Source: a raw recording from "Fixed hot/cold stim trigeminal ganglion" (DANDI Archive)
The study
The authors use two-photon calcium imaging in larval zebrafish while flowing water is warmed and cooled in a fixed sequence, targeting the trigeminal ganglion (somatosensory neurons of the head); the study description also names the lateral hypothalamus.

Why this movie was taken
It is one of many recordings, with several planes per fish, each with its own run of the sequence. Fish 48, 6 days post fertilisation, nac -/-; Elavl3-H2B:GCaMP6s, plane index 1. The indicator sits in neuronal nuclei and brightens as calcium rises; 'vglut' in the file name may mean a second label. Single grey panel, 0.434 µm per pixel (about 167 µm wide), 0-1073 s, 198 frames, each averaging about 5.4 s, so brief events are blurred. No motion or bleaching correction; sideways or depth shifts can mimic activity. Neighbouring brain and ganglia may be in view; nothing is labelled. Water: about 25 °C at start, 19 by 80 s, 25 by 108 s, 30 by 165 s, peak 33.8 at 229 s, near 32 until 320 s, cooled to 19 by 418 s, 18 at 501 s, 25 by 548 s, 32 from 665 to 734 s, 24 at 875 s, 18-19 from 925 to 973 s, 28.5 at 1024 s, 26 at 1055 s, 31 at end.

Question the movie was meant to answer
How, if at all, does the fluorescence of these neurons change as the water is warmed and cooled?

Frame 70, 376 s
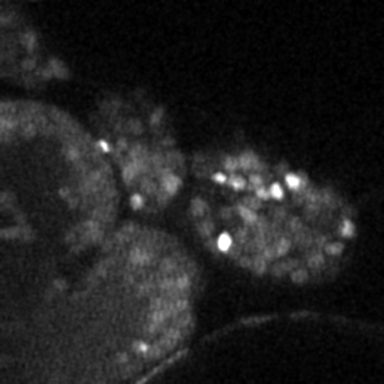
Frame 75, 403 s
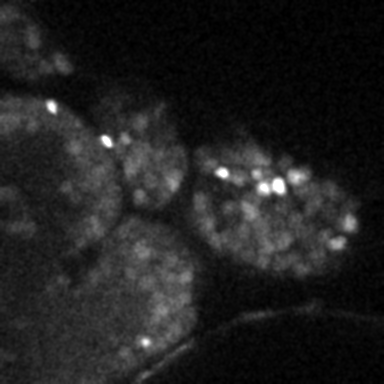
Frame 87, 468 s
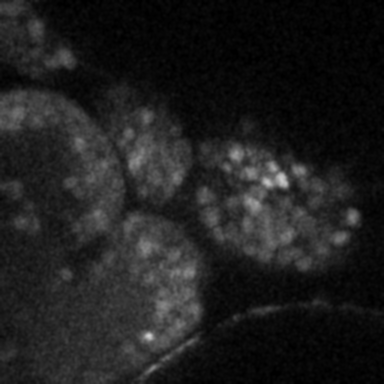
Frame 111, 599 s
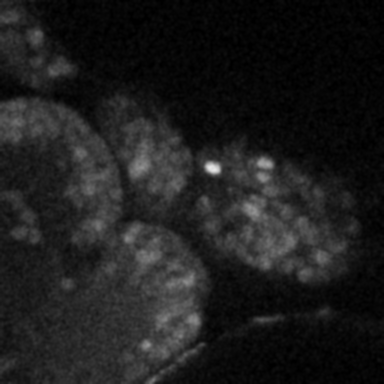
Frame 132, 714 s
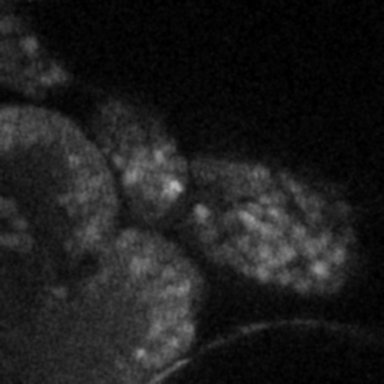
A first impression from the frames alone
Cold-recruited neurons start near 28-30 °C and fade in steady cold, as if they encode a drop from an adapted baseline. Frames: after both warm plateaus the upper-edge group rises while the water is still near 28-30 °C, warmer than the recording's starting 25 °C. It dims in the 18-19 °C hold (447-490 s), and the main group also dims when cooling slows at 812-850 s. Established: zebrafish lack TRPM8, so the cold transducer is uncertain. Inference: an adapting or rate-dependent cold response without TRPM8 fits, though a second wave at 850-866 s during slow cooling needs an extra mechanism.

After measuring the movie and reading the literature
Fish cooling neurons signal drops from recent warmth
In two larval zebrafish, a small group of cells at the edge of a head sensory ganglion brightened when the water became cooler than it had recently been and faded in steady cold, and all 11 cells whose starting point could be compared switched on at a warmer temperature after a warm spell.

Cold-recruited cells in this head ganglion respond to a drop from recent temperature, and the first reader's observation holds. The single-rule version is weaker: an adapted-baseline model describes the population but predicts only 4 of 11 individual cells in fish 48 better than their mean. The decisive experiment, equal steps from several holding temperatures with volumetric imaging, cannot be run on these files.

What is seen: of 11 cells, 6 can be scored from both a cool and a warm start, and all 6 begin at a warmer temperature after the warm plateau (19.9-23.9 °C against 29.1-31.7 °C). All 11 are brighter in cooling water at 28.2 °C than in steady water at 25.2 °C. Near 25 °C, 9 of 11 are brighter during fast than slow cooling. The signal fades in both cold holds (8 and 10 of 11 cells; the second p=0.054). The dimming when cooling slows is not significant (p=0.12).

Movement is the main hazard: fish 48 slides with temperature (r=-0.88). The ramp epochs compared share a plane (correlations 0.93-0.95), but the first cold-hold fade and the 25 °C hold do not (0.84 and about 0.8). Fish 97, whose motion is unrelated to temperature, repeats both in 5 of 5 cells. Its second warm ramp is weak: 3 of 5 cells do not reach the onset level.

The picture is not made by processing: unregistered brightness shows the same order. Averaging over 5.4 s cannot create differences lasting tens of seconds; clipping in five cells hides fading rather than making it. One optical plane is a real limit.

For the population mean in fish 48, the adapted baseline predicts the unseen half at 0.81 and 0.76, against 0.29 and 0.17 for a fixed threshold. Adding tissue lag and slow calcium to the threshold does not help. A slow derivative or a fatiguing threshold succeeds in one direction only (0.77/-0.68; 0.73/-0.04). In fish 97 pure adaptation is no better than a fatiguing threshold (0.34/0.63 against 0.33/0.60), and a mixture with absolute cold is best (0.68/0.78). Thermal history matters; its exact form is open.

The 850-866 s wave involves only some cells and is absent in fish 97, so no group mechanism is needed.

Untested: trigeminal identity, transducer and site of adaptation. Teleosts are published as lacking TRPM8, but nothing here bears on TRPA1 or any channel.

The nearest paper opened, PMC7025288, describes adapting cool fibres in mammals. What is left as new is the fish case, in two animals; four other movies had no usable cells.

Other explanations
1. Depth or sideways motion. Fish 48 moves 18 px with temperature (r=-0.88). Lateral shift does not predict activity; the key ramp epochs share a plane (texture correlation 0.93-0.95); fish 97 motion is unrelated to temperature (-0.05). Not excluded for two items in fish 48: the first cold-hold fade (0.84) and the 25 °C hold comparison (0.79-0.82). Fish 97 repeats both. About 5-8% as main cause.
2. Fixed threshold with tissue lag and slow calcium. Run in a check: lag and slow decay add nothing (0.29/0.17; fish 97 0.36/0.41). About 5% alone.
3. Fixed threshold plus output fatigue. Fish 48 0.73 but -0.04 the other way; fish 97 0.33/0.60, equal to pure adaptation. Itself a form of adaptation; not excluded, about 20%.
4. Cooling rate with slow calcium. Fish 48 0.77 but -0.68 the other way; fish 97 0.33 and -13.9. About 7%.
5. Bleaching or run-down: responses return at 770-970 s. About 1%.
6. Movement or mechanical events at 65, 158, 871, 1008 s recruit a different lower group.

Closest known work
NEAREST OPENED: PMC7025288 (passages), review: mammalian low-threshold cool fibres respond to small drops and adapt rapidly at steady temperature. Same dynamic property; differs in being mammalian, with TRPM8 as the main cooling detector. Left as new: the same kind of response in two fish, with onset measured from different starting temperatures.
PMC5392520 (passages): mouse TRPM8 afferents whose firing appears to reflect dynamic, not static, responses to cooling; the passages read show no test of prior warmth.
PMC7468449 (opened): only its reference list matched; it cites Brenner 2014, a dynamic set point for thermal adaptation through TRPM8 (PMC4197096, not in the open collection). By title the closest idea; not read.
PMC8857925 (passages): all teleosts lack TRPM8; zebrafish TRPA1 reported gated by heat and cold. No neuronal recording.
PMC8456632 (passages): zebrafish cold avoidance needs direct gradient sensing; behaviour only.
PMC9408333 (abstract only): gluk2 knockout zebrafish; no imaging.
Haesemeyer 2015 and 2018 on zebrafish heat perception: cited in PMC8456632, not opened.

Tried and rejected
- Lateral shift as predictor: no power.
- Lagged temperature with slow calcium: no gain over a fixed threshold.
- Slow derivative and fatigue: each fits one direction in fish 48 and fails the other.
- Single-cell version of the adapted-baseline claim: dropped, positive in only 4 of 11 cells in fish 48.
- Deeper planes as replicates: no usable cells.
- Warm-range dips: cells 1 and 7 respond at the 30.6 to 29.2 °C dip, but the group mean and fish 97 do not.
- 850-866 s wave as a group response: only some cells, absent in fish 97.
- Cannot be run here: equal steps from several holding temperatures, volumetric imaging, TRPA1 tests.

